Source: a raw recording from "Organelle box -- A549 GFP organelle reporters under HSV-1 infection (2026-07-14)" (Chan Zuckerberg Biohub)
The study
Live A549 human lung adenocarcinoma cells, each well carrying one GFP-tagged organelle marker, are left uninfected or given mCherry-tagged herpes simplex virus 1 (HSV-1) at MOI 3 and imaged by spinning-disk confocal every 3 h.

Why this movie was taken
It is one of 32 virus-treated fields (wells C5, D5) with this marker; 18 uninfected fields (wells A5, B5) are the controls. The collection was made to follow organelles during infection; this field was not chosen for what it shows. Four panels show one field. Top left: GFP-PNPLA2, a lipid droplet marker, maximum projection that may not span the whole cell depth. Top right: label-free phase reconstructed from brightfield, one plane. Bottom left: the virus's mCherry, which fills infected cells, one plane. Bottom right: Hoechst (DNA), one plane. Six frames, at 0, 3, 6, 9, 12 and 15 h after virus was added; 0.351 µm per pixel. Fluorescence has gamma 0.7 and fixed contrast, and the brightest parts can saturate. Bleaching, drift and focus are uncorrected. Cells can move, divide or detach unseen between frames.

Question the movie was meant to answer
Do the GFP-PNPLA2 signal, cell shape, nuclei and viral mCherry change over 15 h after virus is added, and if so when and in which cells?

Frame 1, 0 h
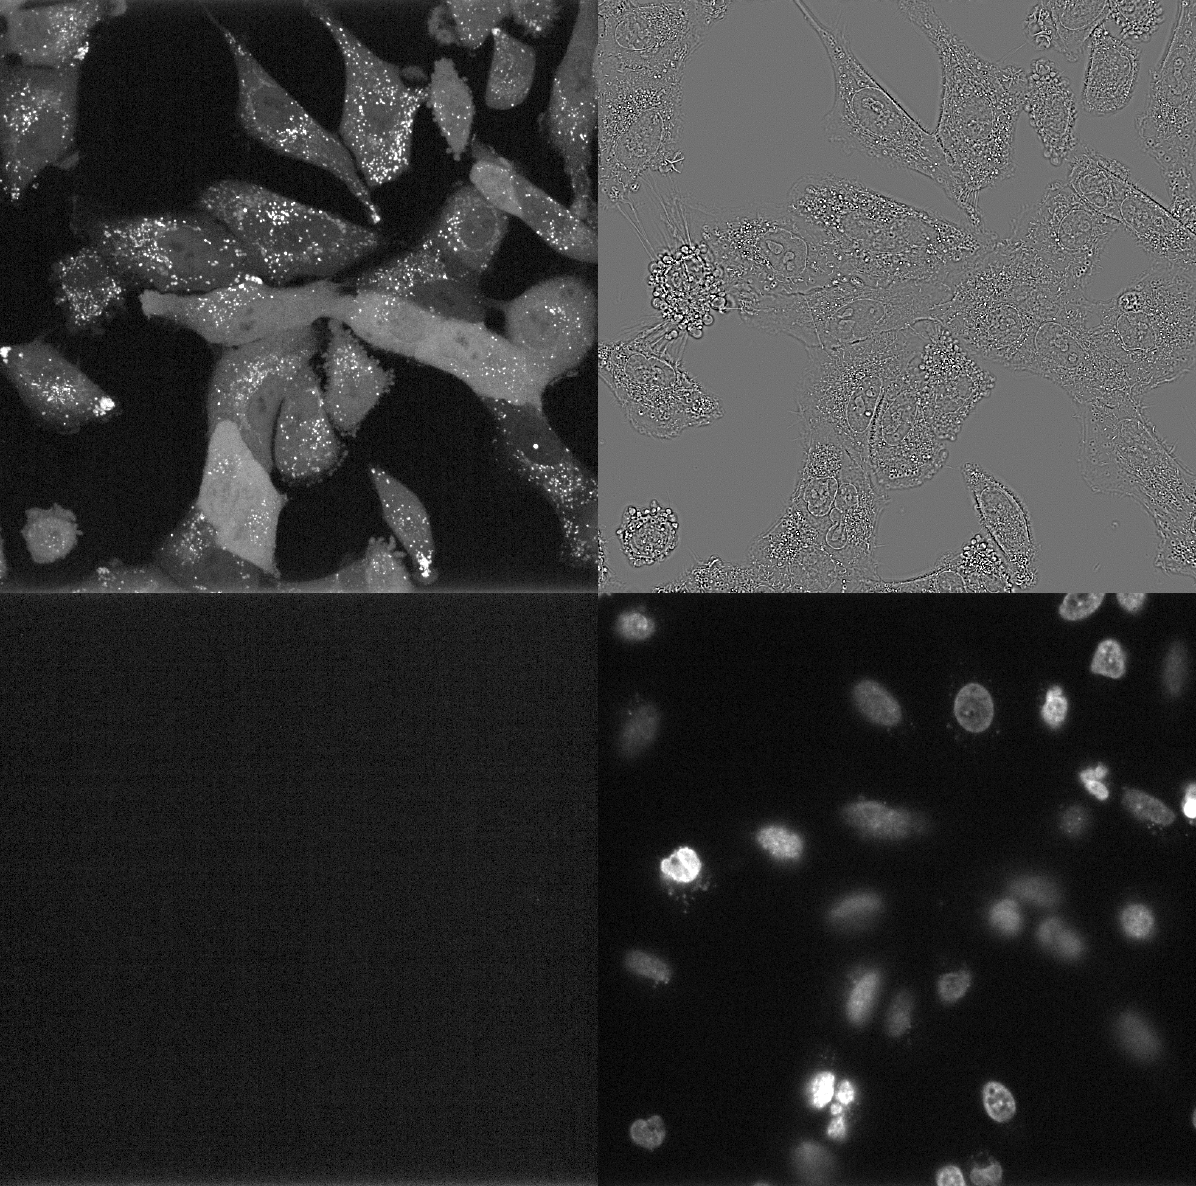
These A549 lung carcinoma cells store fat as triglyceride in lipid droplets. PNPLA2 (also called ATGL) is the lipase that begins breaking it down, and in other work its activity depends on binding droplets and on the co-activator ABHD5. The GFP tag therefore reports where the enzyme sits, not how much fat there is or how fast it is hydrolysed. HSV-1 is known to deliver its DNA to the nucleus, express genes in sequence and reorganise host chromatin. The experiment asks whether droplet-associated PNPLA2, cell shape and nuclei change as infected cells fill with mCherry.

At 0 h, no cell shows mCherry above background, as expected before viral gene expression; this does not show which cells have taken up virus. Most cells are spread or elongated. PNPLA2 sits on many cytoplasmic puncta, probably droplets, over a diffuse pool, and some cells cluster puncta at their tips. A few cells have a strong diffuse pool and few puncta, so expression and droplet load already differ between cells.

Most nuclei are smooth ovals, but some cells are already rounded and blebbed, one holding on by retraction fibres, and a few nuclei are bright, compact or lobed. This stress or death predates any likely viral effect, so later rounding alone cannot be credited to infection.

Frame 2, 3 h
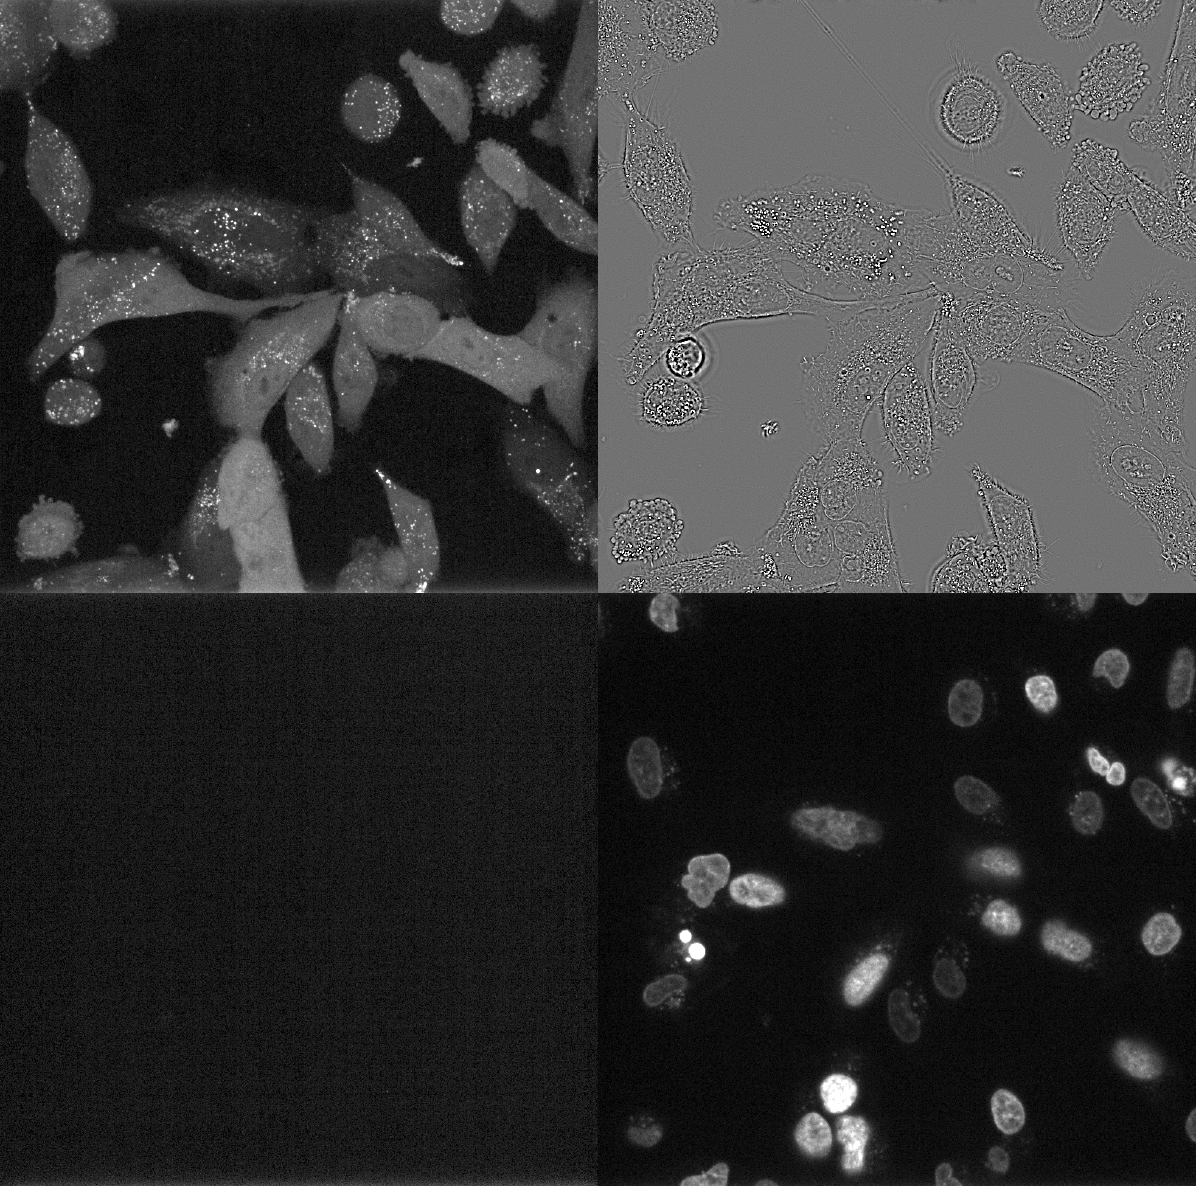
At 3 h the cells have moved and begun to pull in, but none shows mCherry above background, so viral reporter expression is still undetectable. In other work the HSV-1 immediate-early protein ICP4 already forms nuclear foci by 2 h (PMC6832731), so entry and early expression could be under way unseen.

Many cells now carry fewer or dimmer PNPLA2 puncta, while the strong diffuse pool persists in the high-expressing cells. The uninfected fields lose bright puncta too over these hours, by about 10 to 40%, so infection is not needed to explain it; culture conditions, bleaching or focus could each contribute.

Cell-covered area has shrunk from about 52 to 45% of the field, whereas it grew in the uninfected fields, a first hint of retraction. One spindle cell has moved off, leaving a long, thin trailing fibre. Another, probably a spread, droplet-rich cell at 0 h, is now rounded with radiating retraction fibres yet keeps an oval nucleus, so it is not evidently dying. At the left, a small, dense cell has DNA collapsed into bright spheres, probably apoptosis, beside a rounded neighbour. With death already present at 0 h, this cannot be assigned to virus. Most other nuclei remain intact ovals; their sharper outlines probably reflect focus.

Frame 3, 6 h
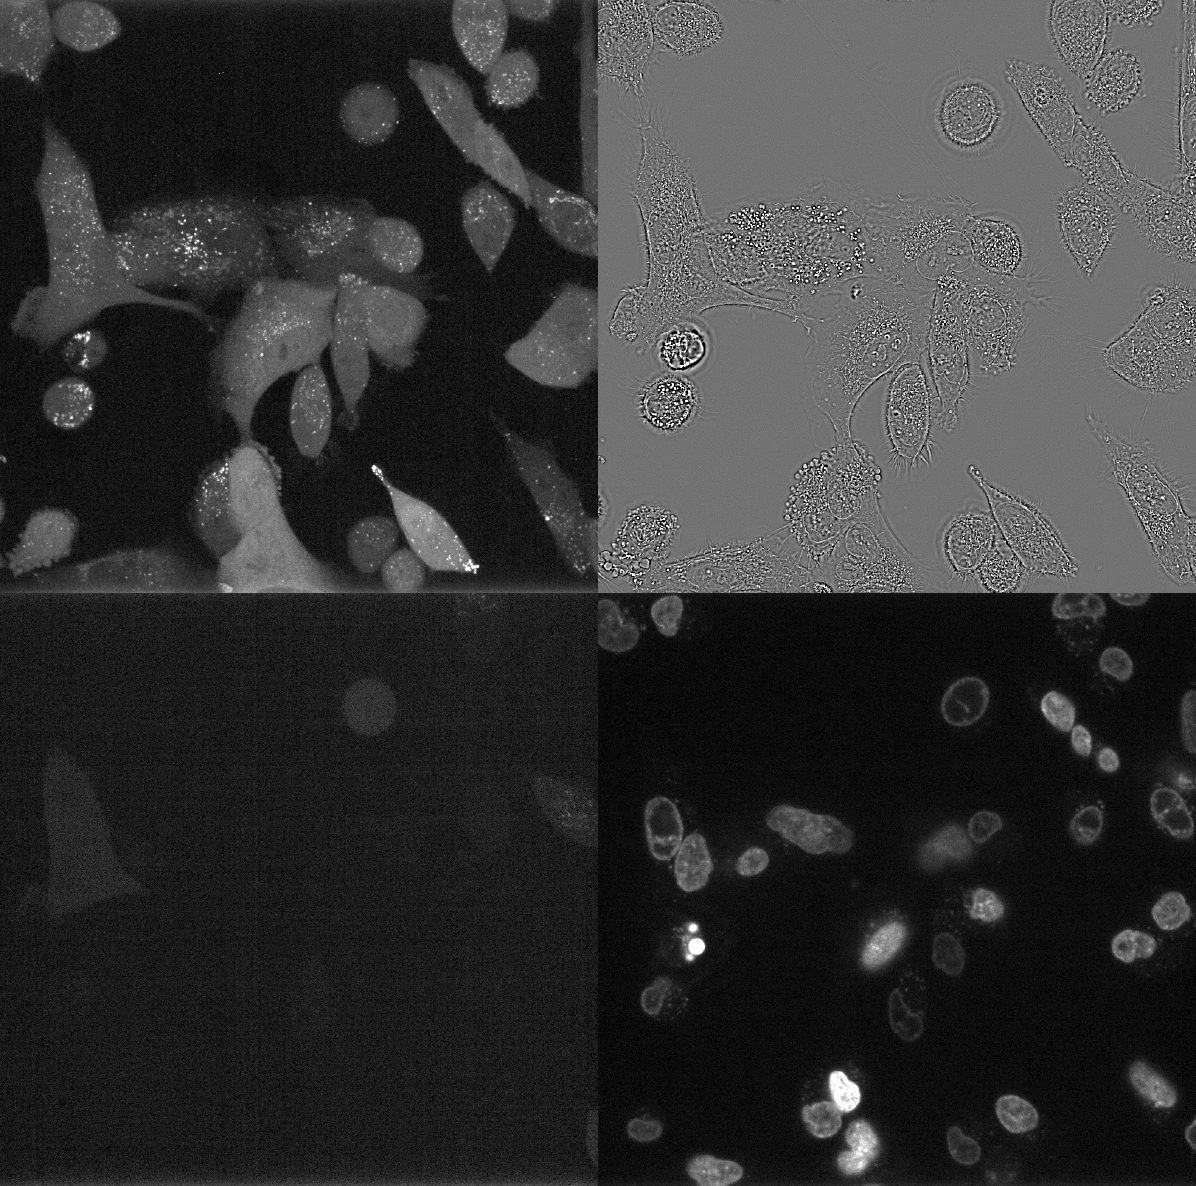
By 6 h, viral gene expression has become detectable in a minority of cells: mCherry weakly fills a spread unit at the left, the round cell near the top and two cells at the right edge. Fainter traces lie in the top cell, the teardrop cell on the right, the spindle below centre and the rounded neighbour of the apoptotic cell. Several of these nuclei now have DNA drawn into a rim or strands around dark spaces. In other work, HSV-1 replication compartments push host chromatin outward from about 4 to 8 h (PMC6832731), the likely cause, although viral DNA is not labelled here. A small round cell right of centre has rim-like DNA without detectable mCherry, perhaps because the reporter lags.

The left unit holds two nuclei in one evenly filled mCherry and PNPLA2 pool. At 3 h two touching cells with different PNPLA2 levels lay there, so they may have fused, although the step was not seen.

Cells are retracting across the field, including mCherry-negative ones, and cover about 40% of it; uninfected cells spread over the same hours. Retraction therefore probably belongs to the virus-treated condition even where the reporter is silent, though rounding alone does not identify an infected cell.

PNPLA2 is not uniform. The round positive cell has fewer, dimmer puncta than at 3 h, the left unit keeps many, and the upper right-edge cell has bright curved perinuclear structures.

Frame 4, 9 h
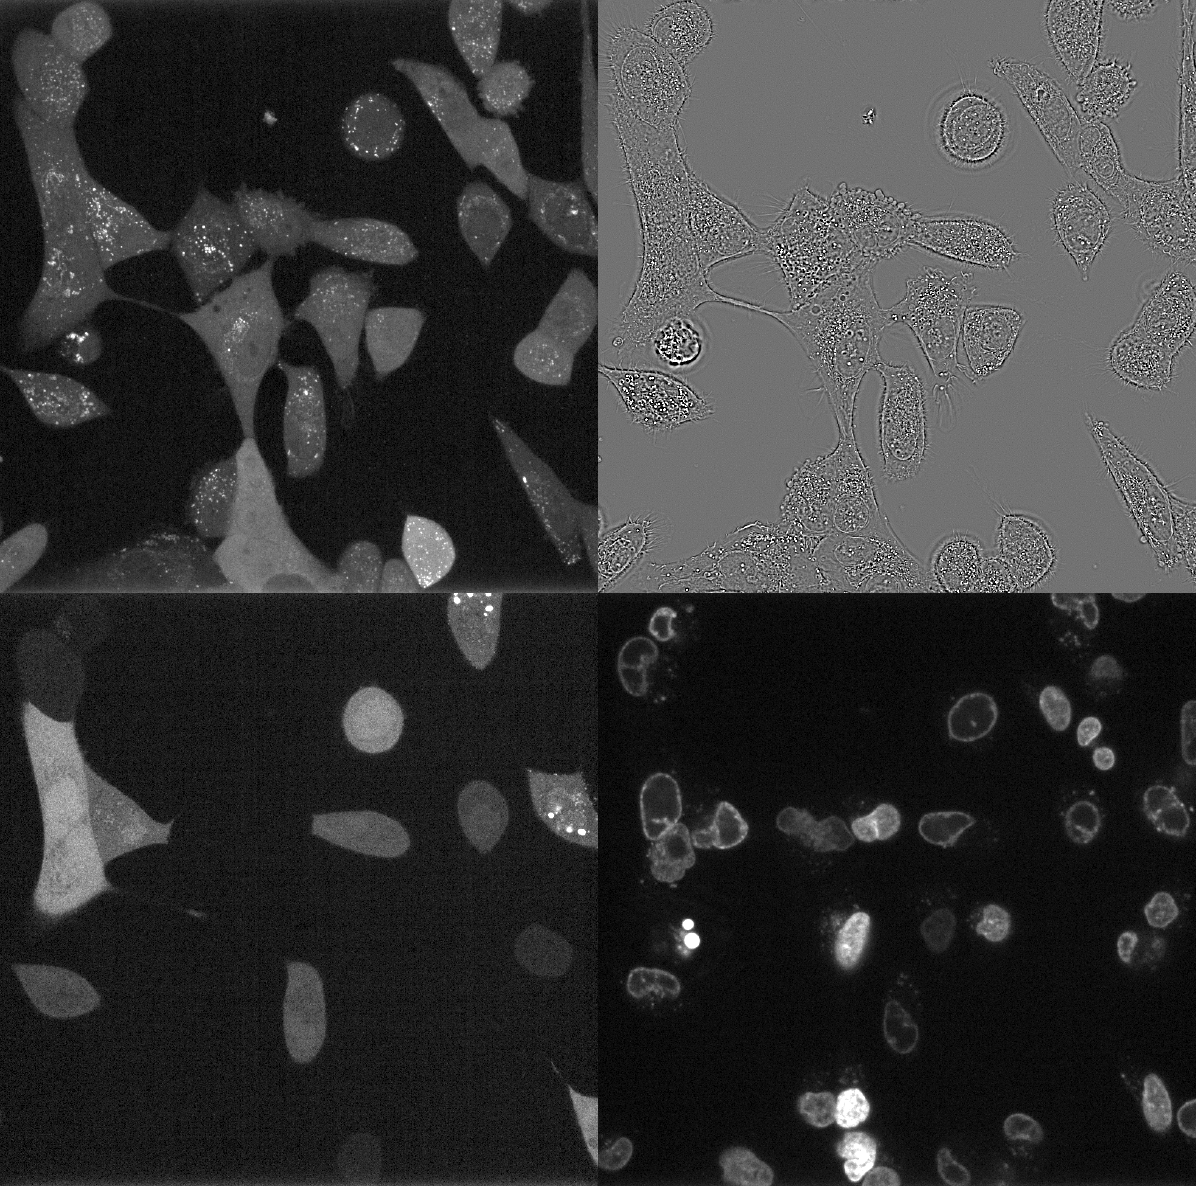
Viral gene expression is now strong and widespread, though unsynchronised. mCherry has risen sharply in the left spread unit and the round cell, and about ten more cells have appeared or brightened from a trace, among them the teardrop cell and the spindle below centre. The mid-field spindle is probably the small round cell that had rim-like DNA without detectable mCherry at 6 h; it is now clearly positive, supporting the idea that nuclear remodelling can precede detectable reporter. The small high-PNPLA2 cell at the bottom now has rim-like DNA and still no mCherry. Most positive nuclei are dark inside with a thin DNA rim, whereas several brightly stained nuclei remain in mCherry-negative cells, including the large high-PNPLA2 cells at the bottom. The top and upper right-edge cells hold bright mCherry bodies, granular at 6 h; they do not match the PNPLA2 structures and could be aggregates or lysosomal reporter.

PNPLA2 still shows no single response. The round cell now has bright peripheral puncta, so its 6 h dimming was not lasting loss; the teardrop cell's puncta are dimmer, while the left cells keep many. Infection does not impose rounding cell by cell either: the rounded neighbour of the apoptotic cell has apparently re-spread into an mCherry-positive spindle, as the mid-field cell probably has.

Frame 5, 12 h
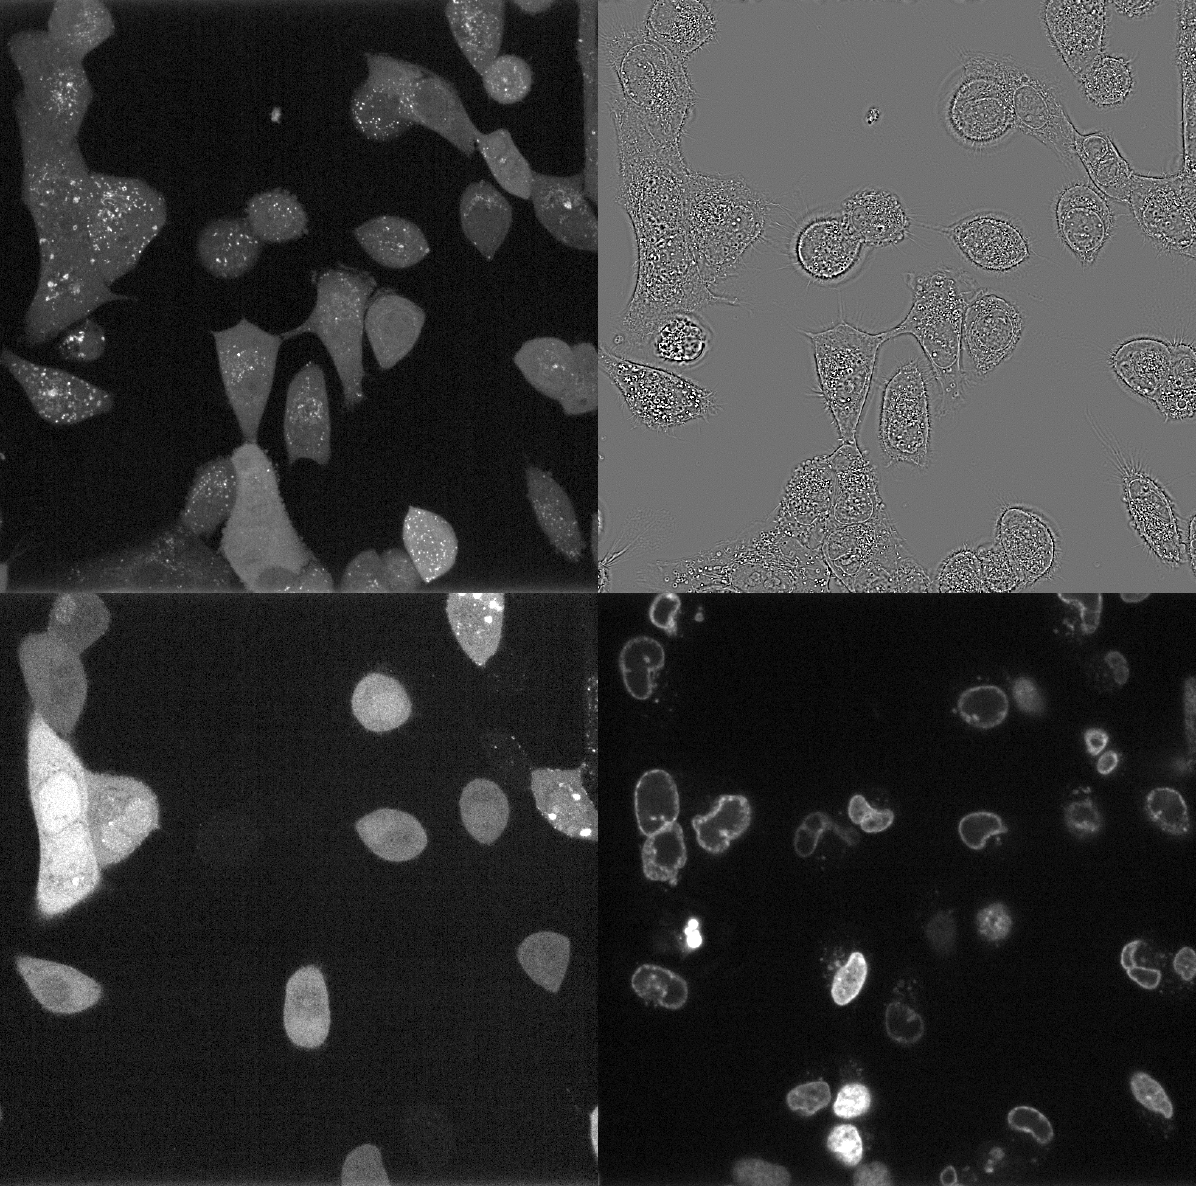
Infected cells are deepening viral gene expression, and cells across the field continue to lose their extensions. mCherry rises in the left group and strengthens in the two cells above it, whose DNA was already rim-like at 9 h. In the brightest unit it is stronger in the nuclei than in the cytoplasm, whereas the lower-left cell shows the reverse. New faint signal, with small bright dots, appears in a narrow cell at the right edge and a neighbouring cell with two small nuclei, both next to the right-edge cell that already holds mCherry bodies. The round cell at upper right shows a trace.

The triangular positive cell has withdrawn its pointed tip and the mid-field spindle has shortened to a lens, consistent with weakening adhesion or cytoskeletal remodelling. The mCherry-negative spindle at lower right has also shortened, leaving retraction fibres, so contraction does not require detectable reporter. Uninfected cells meanwhile stay spread toward confluence, which makes this retraction a probable effect of the virus-treated condition.

One punctate central cell has rounded, with fewer bright PNPLA2 puncta and only a trace of mCherry. Conversely, the small high-PNPLA2 cell at the bottom keeps distinct puncta with rim-like DNA and barely detectable mCherry. PNPLA2 still has no uniform response.

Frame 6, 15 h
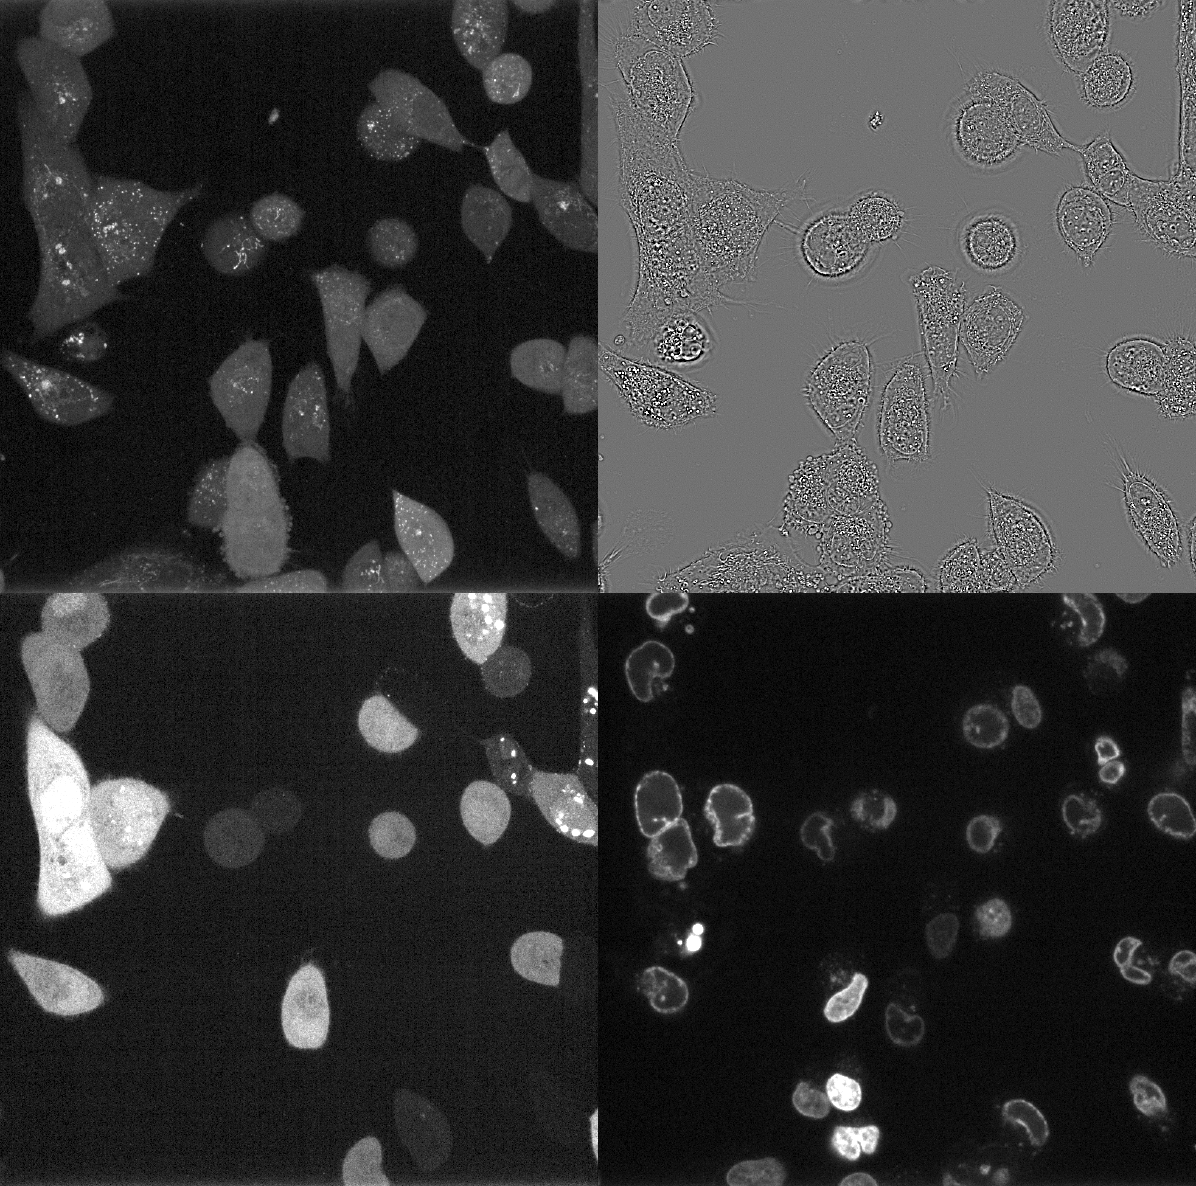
More cells have entered detectable viral gene expression, and mCherry has risen further in most already positive ones. One of the two central rounded cells is newly positive; the other, the round cell at upper right and the small high-PNPLA2 cell at the bottom have brightened from traces, and the lower-right spindle shows a first trace. The bottom cell had rim-like DNA at 9 h, before any mCherry, again consistent with remodelling ahead of the reporter. The narrow right-edge cell and its neighbour with two small nuclei now hold larger, brighter mCherry bodies. Most touching neighbours keep sharp mCherry boundaries, so fusion is not widespread, but the two nuclei at the left still share one brightly filled cytoplasm.

The positive lens-shaped cell has rounded completely, probably through adhesion loss, and its PNPLA2 puncta are dimmer. Yet one left-group positive cell and the bottom cell have extended points. The large high-PNPLA2 bottom cell with bright, lobed DNA has retracted with a blebbed margin while still mCherry-negative.

Cells now cover only about 31% of the field, from 52% at 0 h, while uninfected fields have filled in. PNPLA2 is more clustered near nuclei in some left-hand cells but dimmer in others, and uninfected cells dim as much. Retraction and nuclear remodelling therefore separate virus-treated from uninfected fields, and remodelling follows infection best within single cells.

